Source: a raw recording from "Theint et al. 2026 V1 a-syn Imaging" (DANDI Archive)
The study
Thy1-jRGECO1a mice are injected in primary visual cortex (V1) with alpha-synuclein pre-formed fibrils, which seed aggregates, or a control solution, then imaged awake through a cranial window over the following months, as a model of Lewy body dementia.

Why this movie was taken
It is one of many sessions, with either a black screen (spontaneous activity) or drifting gratings, collected to compare neuronal activity between treatments and over time. Here an awake head-fixed mouse faces a black screen 4 months after injection; the file does not say which injection it had. Two-photon imaging of upper layers of V1. Left: jRGECO1a fluorescence, brighter when neurons and their processes fire; aggregates are not reported. Right: same field, dF/F against each pixel's 30th percentile in this clip, 0% black to +62% white; faint flickering grain is photon noise. Excerpt of 59.6 s (raw frames 1500-2099 of 3000, recorded at 10 Hz), 4 averaged per frame, about 0.4 s apart. Pixels 1.1 µm, each panel about 0.4 mm wide. Rigidly aligned and smoothed; motion in depth remains, bleaching is uncorrected, brief events are blurred by averaging, and the view may be rotated or mirrored.

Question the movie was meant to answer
Which cells or processes show spontaneous calcium rises without a visual stimulus, how often, where, and are any of them simultaneous?

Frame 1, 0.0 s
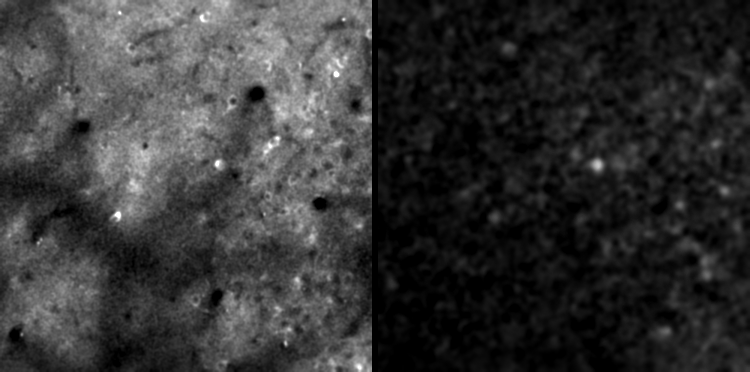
The upper layers of V1 are mostly quiet as the clip opens, with one compact site clearly active. Its dF/F rise coincides with a small, bright, filled body near the middle of the field, probably a neuronal soma, though a process cut end-on is possible. Several fainter rises lie mainly on the side where cell bodies are crowded; one frame cannot show whether these are calcium events or noise.

In Thy1 lines the indicator is mostly in excitatory neurons. Spikes open voltage-gated calcium channels, and calcium binding brightens jRGECO1a within tens of milliseconds, followed by a slower decay as calcium is cleared. The hazy glow is neuropil, the mesh of dendrites and axons. Small dark spots and faint rings among it are probably nuclei excluding the sensor or unlabelled cells; larger round voids are probably penetrating vessels, and broad dim bands are probably shadows of surface vessels. The smoother neuropil elsewhere suggests a slightly tilted plane that is partly shallower.

Without visual drive, firing here should come from recurrent cortical, thalamic and arousal-related input. In other models, alpha-synuclein aggregates disturb synapses and excitability, but the treatment is unknown here and persistently bright bodies cannot be read as aggregates. The test is which sites fire, how often, and whether any fire together.

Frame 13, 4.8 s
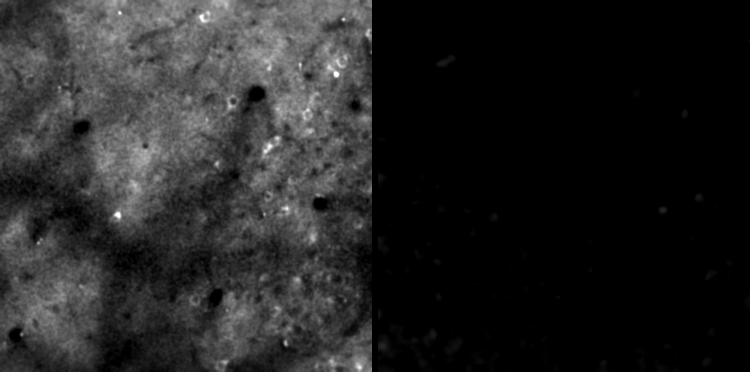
Individual neurons are firing in short, scattered bouts rather than as one population. The central body that opened the clip has halved by 0.4 s, which fits calcium clearance and jRGECO1a's half-decay of about 0.4 s in mouse V1 (PMC4846379); it rises briefly again at 2.0 and 3.6 s. At 0.8 s two compact somata on the cell-rich side and a ring-shaped cell beside a vessel brighten together. The strongest rises follow at 1.2 s: a soma at the cell-rich edge that began at 0.8 s, and another about 25 µm from one of the 0.8 s pair. A cell at another edge rises at 2.4 s, a small cluster of cell-rich neighbours at 3.2 s, one of them at a site active at 0.8 s, and one more cell-rich soma flares at 4.4 s. By 4.8 s almost nothing is left.

These coincidences could reflect shared local input or chance; 0.4 s averaging cannot separate them or order the spikes.

At 1.6 s the whole field dims by about 10% within one frame, to below its usual level. Depth motion is a likelier cause than sudden silencing of the network.

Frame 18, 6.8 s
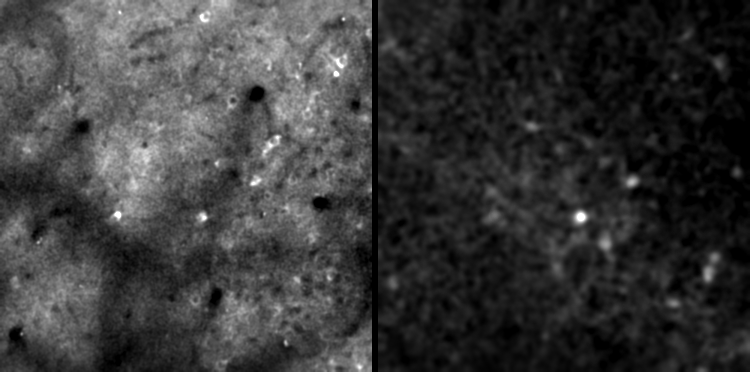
Firing picks up again, with neurons going off in sequence rather than as one population event. At 6.0 s an already bright, elongated body near a penetrating vessel flares by about 50%, with a faint tail that is probably its proximal dendrite. Weaker rises appear at the field's edge, one at a ring-shaped soma. The main flare has halved by 6.4 s and is small by 6.8 s, as expected from calcium clearance after a brief burst.

By then a second compact central body, about 60 µm from the one active at the opening, has lit up, and it is brighter still at 6.8 s, so it probably keeps firing. It was faint at rest and gains 60-70% within two frames. An elongated body nearby starts faintly at 6.4 s and strengthens alongside it, while weaker sites rise just beside the second central body and on the cell-rich side. This overlap could mean shared input or chance.

The diffuse neuropil rise is strongest around the centre at 6.8 s. It could be summed dendritic and axonal activity. The fine texture of tissue far from these cells changes in the same frame, however, so a shift of the imaged plane may also be bringing some of them into view.

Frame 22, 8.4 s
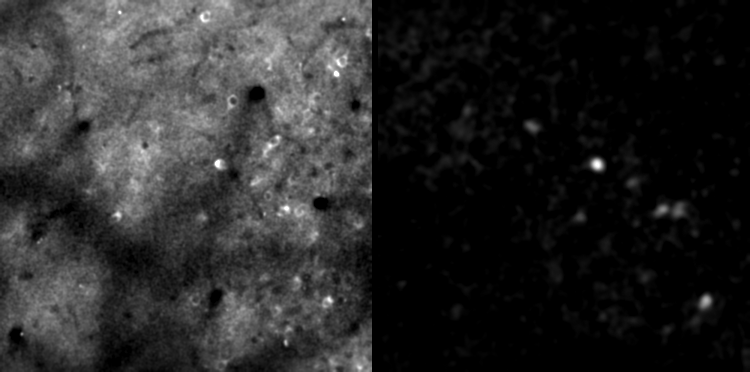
Activity passes among a handful of neurons in a staggered sequence, with overlap but no population-wide event. The second central body peaks at 6.8 s and falls to about a third by 8.4 s. The elongated body that began alongside it peaks later, at 7.2-7.6 s, so the two follow different courses.

On the cell-rich side, one soma rises at 7.2 s and its immediate neighbour, about 20 µm away, joins at 8.0 s. Local recurrent excitation or common input could explain this, as could chance. Another soma there brightens at 7.6 s, dips, then recovers by 8.4 s, probably two bursts. The central body that opened the clip starts again at 8.0 s and becomes the strongest site at 8.4 s.

Thin oblique strands at 7.2-8.0 s could be active dendrites or axons. The fine texture of tissue more than 100 µm away is also altered from 6.8 to 8.0 s and largely reverts by 8.4 s. The imaged plane therefore probably shifted, and the elongated body, the strands and some weak sites may have been brought into focus rather than activated. The opening body's rise comes as this shift subsides, so it is better evidence of firing.

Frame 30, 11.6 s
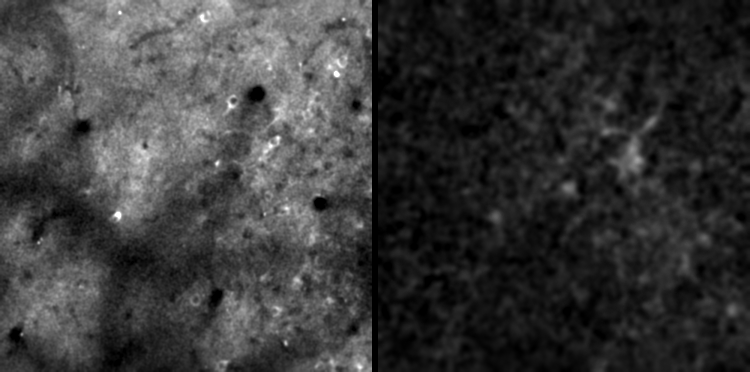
Firing hands over from one group of neurons to another, lapses, then gives way to a branched rise. The opening central body and the neighbouring pair on the cell-rich side intensify together by 8.8 s. A ring-shaped soma about 20 µm from the pair flares at 9.2 s while they are still active and is strongest at 9.6 s, when the pair has faded and the central body is weak; it is much reduced by 10.0 s. This suggests local coupling, though chance remains possible.

A ring-shaped neuron beside a vessel, on the other side of the field's centre from the one active at 0.8 s, starts at 8.8 s, stays near 60% above rest from 9.2 to 10.0 s and fades by 11.2 s. That duration suggests repeated spikes; its dark centre is probably the nucleus excluding jRGECO1a, and a thin process extends from it. Other cell-rich somata rise weakly from 10.0 s.

At 11.6 s a branching patch brightens near the elongated bodies, probably dendrites of one neuron, whose soma may lie outside the plane. Dendritic spikes or back-propagating action potentials could cause this. The accompanying diffuse neuropil rise may partly reflect depth motion.

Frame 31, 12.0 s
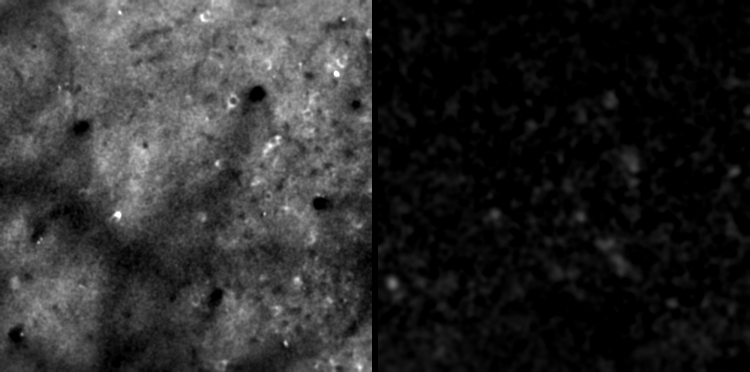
The branched rise collapses within one 0.4 s frame, leaving only a weak residue at its core while the thin arms vanish. Thin dendrites clear calcium quickly because they have much membrane, and therefore many pumps, for their volume, so a brief dendritic event could fade this way. However, the neuropil dims across the whole field at the same moment, and faint ring-shaped somata appear that were not visible at 11.6 s, which points to a shift in depth. The branched pattern at 11.6 s is therefore less secure as a calcium event than I suggested, because dendrites moving into and out of focus could produce part of it.

Against the darker background, a compact body near the field's edge, away from the cell-rich side, becomes the strongest site, and a smaller one rises near the centre. Both look like soft, round somata newly visible in the fluorescence, so they may be firing weakly or simply entering the plane. No population event is evident.

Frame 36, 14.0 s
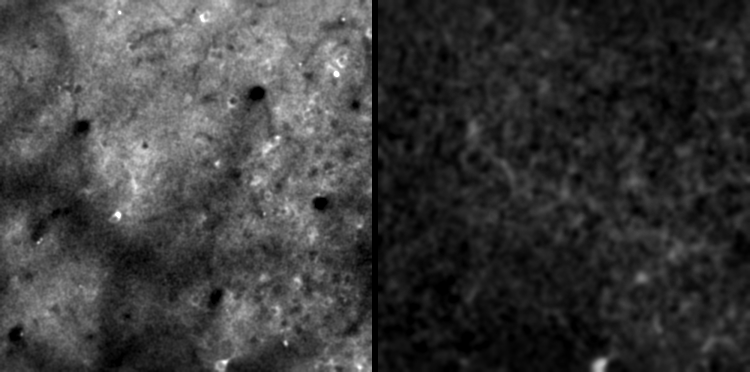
Single neurons keep firing in turn, ending with a strong soma rise at the field's edge. The edge body noted at 12.0 s stays bright through 13.2 s and is gone by 13.6 s. Because it outlasts the neuropil's dimming at 12.4 s and partial return at 12.8 s, repeated firing now looks likelier than a focus shift alone. What appears to be the central body flares at 12.8 s and is nearly gone by 13.2 s, which fits a brief burst.

At 13.2 s three separate sites away from the cell-rich side rise together, one at a soma newly visible in the fluorescence. They fade unevenly, and an elongated one persists to 14.0 s, so shared input, chance or depth motion could explain the overlap. The final edge soma builds from 13.2 s and is strongest at 14.0 s.

A thin, curved process, probably a dendrite or axon, also appears at 14.0 s. It and the field-wide neuropil rise coincide with ring-shaped somata blurring, so refocusing may contribute; this is not clear population firing.

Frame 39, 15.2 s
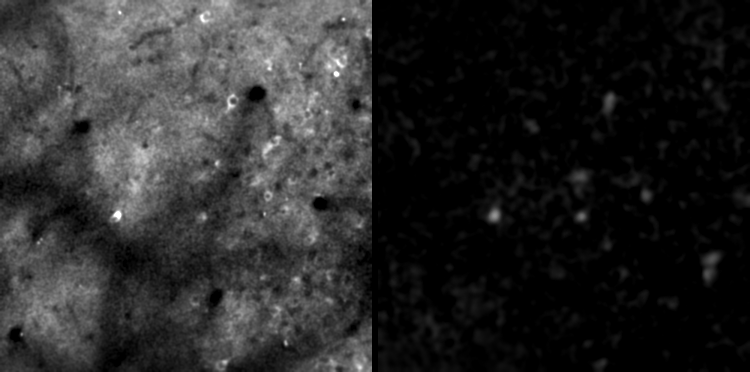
Neurons keep firing in a staggered relay, and one cell fires again. The edge soma active at 14.0 s stays strong through 14.8 s and is well down by 15.2 s, which suggests a burst of repeated spikes. Another soma, away from the cell-rich side, flares only at 14.4 s, probably a much briefer burst.

The ring-shaped neuron beside the vessel, active at 8.8-10.4 s, starts faintly at 14.4 s, peaks at 14.8 s and is weaker by 15.2 s. This is its second clear bout.

The second central body and a ring-shaped soma on the cell-rich side are both up at 14.8 and 15.2 s, so they overlap. At 15.2 s a persistently bright body far from that side and an adjoining pair on it also rise. Several overlapping sites could share input, but their histories differ.

The neuropil loses nearly all of its rise between 14.8 and 15.2 s, about 7% in one frame. That is faster than its fall in the frame before and faster than jRGECO1a's usual half-decay would suggest, so depth motion probably adds to any drop in activity.

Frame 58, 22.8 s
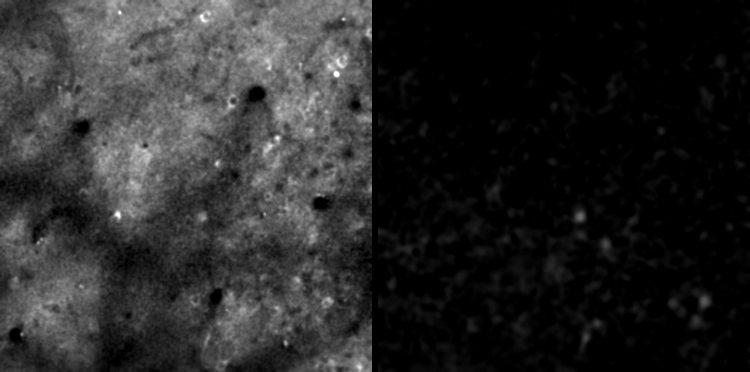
Activity continues as a relay of mostly single, sometimes strong, neuronal bursts. By 16.4 s the sites overlapping at 15.2 s have faded, so they did not become a sustained ensemble, and one soma on the cell-rich side dominates instead. A ring-shaped neuron on that side gives one of the strongest rises so far at 17.6 s, probably several closely spaced spikes, alongside a weak, diffuse neuropil rise. By 19.2 s it has gone quiet while a small, already bright body nearer the centre flares, with a weaker site about 20 µm away. At 20.4 s three separate sites rise together, and at 21.6 s a ring-shaped soma close to the 19.2 s body is active; shared input or chance could explain either.

At 22.8 s two cells recur weakly: the central body seen at 15.2 s, and the 17.6 s neuron with a few faint neighbours. A thin process sharpens elsewhere, probably a dendrite or axon, though refocusing could reveal it. Nothing resembles a population-wide burst.

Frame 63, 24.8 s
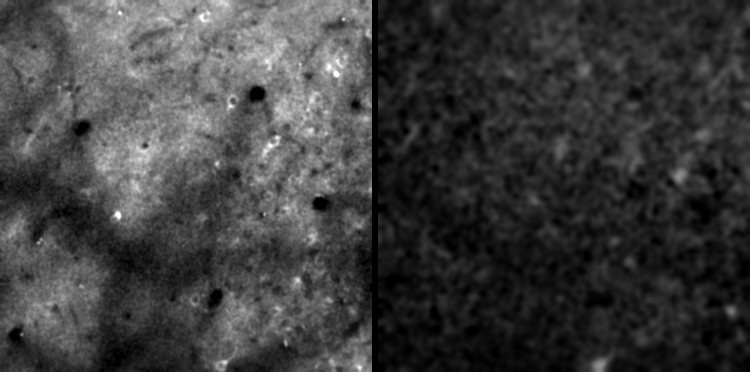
The network passes through a brief lull, then single neurons resume firing. The central body active at 22.8 s holds through 23.2 s, with a weaker site beside it, and is nearly gone by 23.6 s, while the ring-shaped neuron and its neighbours on the cell-rich side also fade. At 24.0 s almost no site stands out.

One compact soma at the edge of the cell-rich side then flares at 24.4 s and is down to a faint residue by 24.8 s, the strongest event of this stretch and probably a short burst of spikes. As it fades, a different soma at another edge lights up with a thin process attached, probably a dendrite, and a weaker cell-rich site strengthens, so activity again passes between cells.

The diffuse neuropil rise at 24.4-24.8 s could be summed input to many dendrites and axons. However, an oblique process and a ring-shaped soma beside a vessel sharpen with it, so a depth shift probably contributes.

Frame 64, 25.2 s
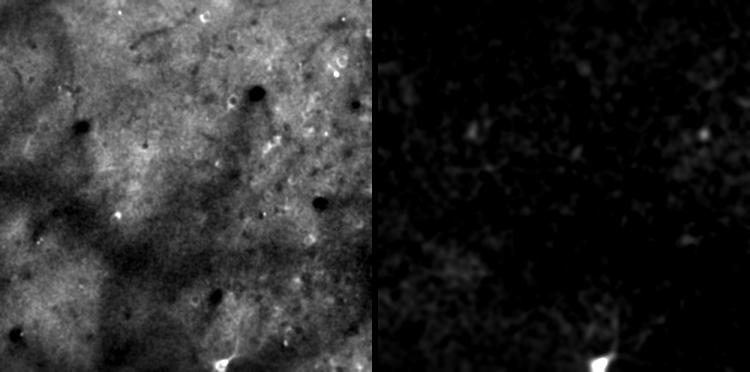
One neuron at the field's edge, the soma that lit up with its process at 24.8 s, now fires much harder, giving one of the strongest rises so far. Its cell body reaches the top of the dF/F scale while the surrounding neuropil falls, so real calcium entry is likelier than refocusing alone. The build-up over two frames suggests a burst of closely spaced spikes, each adding calcium before the last is cleared. The attached thin process brightens too, probably a dendrite invaded by back-propagating action potentials, and faint strands nearby may be finer branches.

This neuron fires largely alone. The cell-rich site that had strengthened at 24.8 s fades, and one small body elsewhere on that side rises modestly.

The neuropil dims nearly everywhere as a dark, vessel-like branch and a ring-shaped soma sharpen and the oblique process fades. This points to depth motion rather than silencing, and makes the diffuse rise at 24.4-24.8 s less secure as activity.

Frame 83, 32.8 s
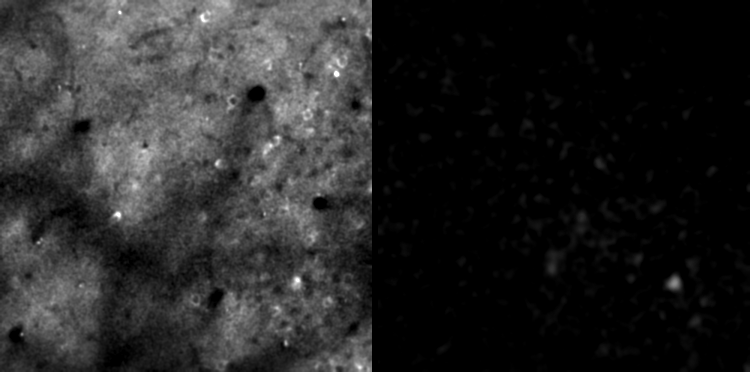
Firing again passes between neurons, with small coincidences but no population-wide burst. The edge neuron's large rise is down to a faint residue by 26.4 s, as expected once its burst stops and calcium is cleared; it rises modestly again at 27.6 s, probably from fewer spikes. At 26.4 s a soma on the cell-rich side is active about 20 µm from the small body that was up at 25.2 s, and at 26.8 s the second central body and another cell-rich soma flare together.

At 28.8 s the opening central body and a slender elongated cell are active together, while the 26.4 s soma recurs and is stronger at 29.2 s. The slender cell lies within 20 µm of the elongated body that flared at 6.0 s, but that body itself stays quiet. The neuropil is dark then, so a general brightening cannot explain the overlap; shared input or chance could.

Few sites stand out at 30.4 s. The opening body then fires hard for a single frame at 30.8 s, rising about 65%. A compact body weakly active at 28.8 s follows at 31.2-31.6 s with one of the strongest rises so far, and from 32.4 s a different soma dominates. The diffuse neuropil rise at 31.2-31.6 s fades quickly and may partly be depth motion.

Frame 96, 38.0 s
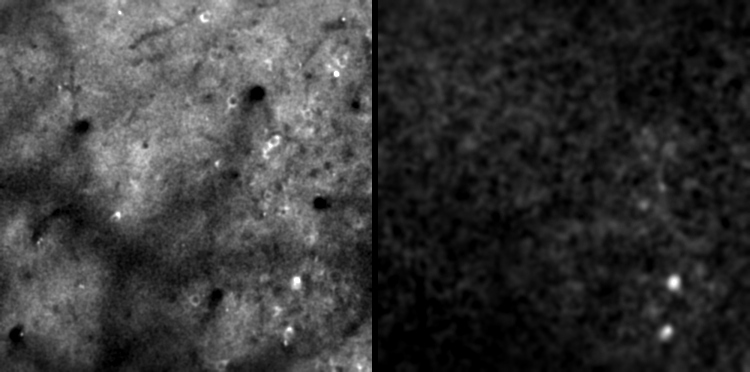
The cell-rich side now gives a clear coincidence: four somata, spread over more than 150 µm, are active together at 37.2 s. They stand out from a neuropil little brighter than at 36.4 s, when almost nothing was active, so calcium entry is likelier than refocusing. Recurrent excitation or shared input, perhaps arousal-related, could recruit such a subset; chance remains possible, and most neighbours stay quiet, so this is not a population burst.

One of the four is the soma active at 32.4-32.8 s. It was quiet by 33.6 s, saturates the scale at 37.6 s and stays strong at 38.0 s, after the other three have largely faded, probably because it keeps spiking. A different soma joins it by 38.0 s, so membership shifts quickly.

Earlier, scattered weaker rises precede 35.2 s, when the second central body and a distant ring-shaped cell-rich soma flare together. Both fade by 36.4 s, and the opening central body then fires briefly at 36.8 s. The diffuse neuropil rise and faint thin process at 38.0 s could be dendritic or axonal activity, or depth motion.

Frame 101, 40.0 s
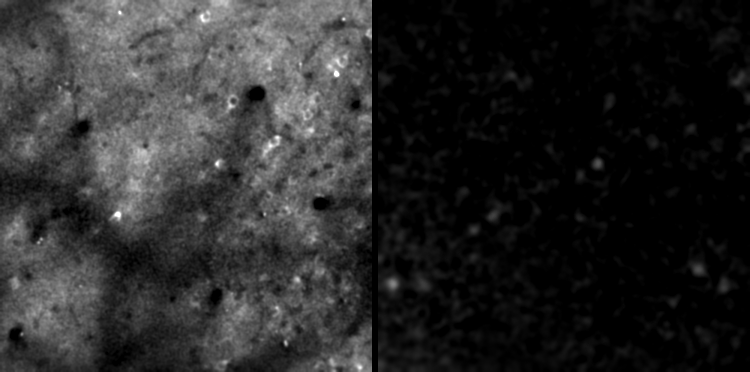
At 39.2 s five neurons are active together, with somata up to about 300 µm apart. First the 38.0 s cell-rich pair fades. The elongated body near the penetrating vessel, the one that flared at 6.0 s, then flares at 38.8 s and is already declining when the others peak, so onsets are staggered. A distant soma away from the cell-rich side and one cell-rich soma start by 38.8 s and are much stronger at 39.2 s, joined by a cell-rich neighbour about 30 µm away.

The ring-shaped neuron beside the vessel also joins, in its third clear bout after 8.8 and 14.8 s, with a thin process, probably a dendrite, brightening beside it. Such spread would fit shared input, perhaps arousal-related, better than purely local coupling. However, five independently firing sites would also line up in a few frames of such a clip by chance.

All five fade through 39.6 s and are faint or gone by 40.0 s, fitting brief bursts, while the opening central body rises weakly. The neuropil rises and falls alongside. The fine texture of the tissue is also altered at this moment, so plane motion as well as summed activity probably contributes to that diffuse change.

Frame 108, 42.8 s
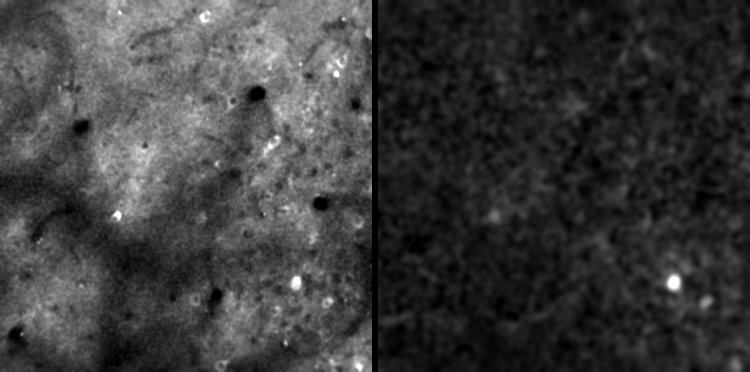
Firing stays sparse, then two somata on the cell-rich side give some of the excerpt's strongest rises. The second central body, faint at rest, flares at 40.4 s and fades by 41.2 s; it lies about 60 µm from the already bright opening body that rose at 40.0 s.

On the cell-rich side, two adjoining sites about 10 µm apart seem to alternate. One is weak at 40.0 s, its neighbour rises at 40.4 s, both are up at 40.8 s, and the first then flares to more than 80% above rest at 41.2 s and is fading at 41.6 s. Local coupling is possible, and small focus shifts could mimic the weak exchange, but hardly the flare itself, which comes while the neuropil is dark. A bright corner body rises at 42.4 s.

A further soma, the one that saturated the scale at 37.6 s, starts weakly at 42.4 s and saturates it again at 42.8 s, probably through closely spaced spikes, with a weaker ring-shaped cell active about 40 µm away. The neuropil rises too, revealing a long, thin process, while some bright bodies fade, so depth motion probably contributes to the diffuse rise but hardly explains this soma's.

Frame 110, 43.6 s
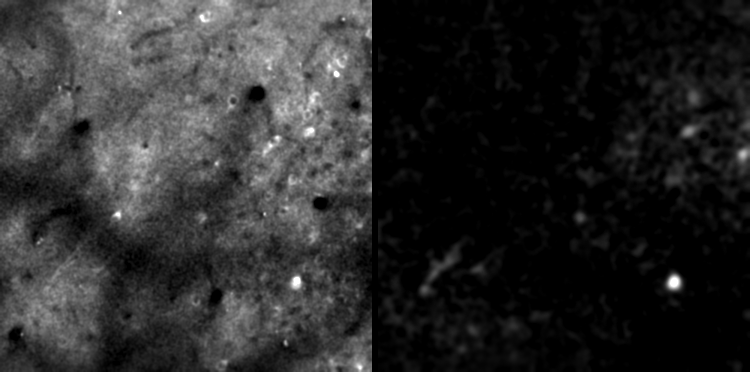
The soma that saturated the scale at 42.8 s keeps firing while most of its surroundings go quiet. It is slightly larger in dF/F at 43.2 s and only a little reduced at 43.6 s, even as the neuropil falls steeply. This supports real calcium entry over refocusing, and a plateau this long probably means spikes continued past the onset. Its ring-shaped neighbour about 40 µm away is essentially gone by 43.2 s, so the two did not share a lasting drive.

Elsewhere on the cell-rich side, an edge soma starts weakly at 43.2 s and strengthens by 43.6 s, when a compact body newly visible in the fluorescence joins it. A weaker site nearby and a faint central one persist through both frames. This overlap could be shared input or chance.

Far from that side, a branched process appears at 43.6 s with thin oblique strands, probably dendrites. The simultaneous neuropil collapse makes a depth shift as likely as dendritic calcium.

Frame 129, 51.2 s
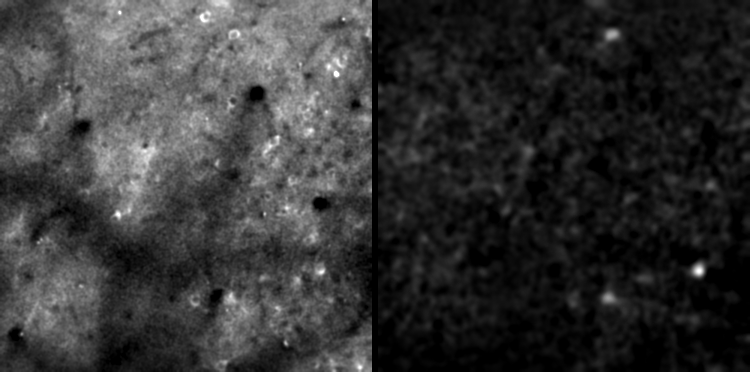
Two neurons on the cell-rich side now fire together twice, a hint of a recurring pairing. At 46.0 s a soma beside a penetrating vessel, weakly active at 44.8 s, flares with a short process while a cell about 100 µm away rises weakly. Both are up again at 51.2 s with their strengths reversed, which could mean shared input, although two coincidences could be chance.

The soma that saturated the scale at 43.6 s is quiet by 44.8 s but rises again by about 40% at 45.2 s, when the opening central body fires hard. An edge soma with an attached process fires hard at 46.0 s, is quiet at 47.2 s and is strong again at 48.4-48.8 s, probably two bursts. The neuropil is dark in both bouts, favouring real calcium entry. At 47.2 s the two central bodies about 60 µm apart are active together.

At 49.2 s about six sites, mostly on the cell-rich side, are up at once, but the neuropil rises too, so part of this may be refocusing. By 50.4 s the ring-shaped cell beside the vessel, active at 0.8 s, fires again, and a distant ring-shaped soma brightens by 51.2 s. The oblique process reappears at 50.0 s where the branched one lay at 43.6 s, again with dim neuropil, strengthening the depth-motion reading.

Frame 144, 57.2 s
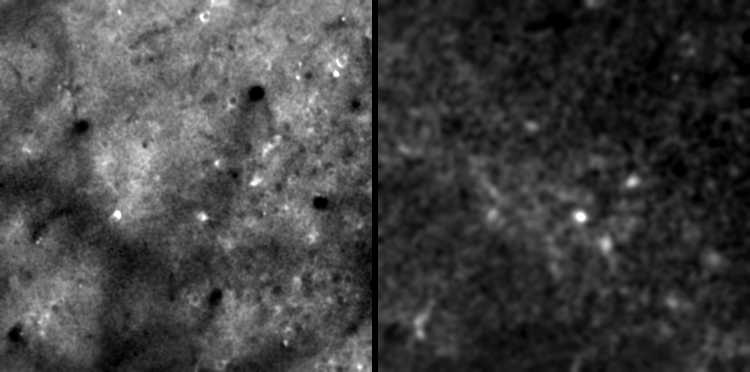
The two central neurons about 60 µm apart, also co-active at 47.2 s, fire together again. The second central body is up at 54.8 s with a cell-rich soma, and the opening body joins at 55.2 s, when the neuropil is dark and the tissue pattern is close to its usual state, so calcium entry is likelier than refocusing. The opening body saturates the scale at 55.6-56.0 s and is nearly gone by 57.2 s, while the second dips at 56.4 s and then strengthens. The clip so far gives no support for a stable pairing: their traces barely correlate (r about 0.1), so chance is a sufficient explanation.

The cell-rich pairing from 51.2 s does not last. By 52.0 s a neighbour about 30 µm away dominates and saturates the scale at 52.4 s, a corner body is strongly active, and the soma beside the vessel is weak. At 53.2 s the whole field dims by about 11% and recovers in the next frame, too brief and complete for a network lull, so plane motion is likelier.

At 57.2 s an elongated body and another near the centre brighten with the diffuse neuropil and oblique strands. The texture of distant tissue now matches that at 6.8-8.0 s, when these same sites were bright, so a return to the same plane probably explains much of this.

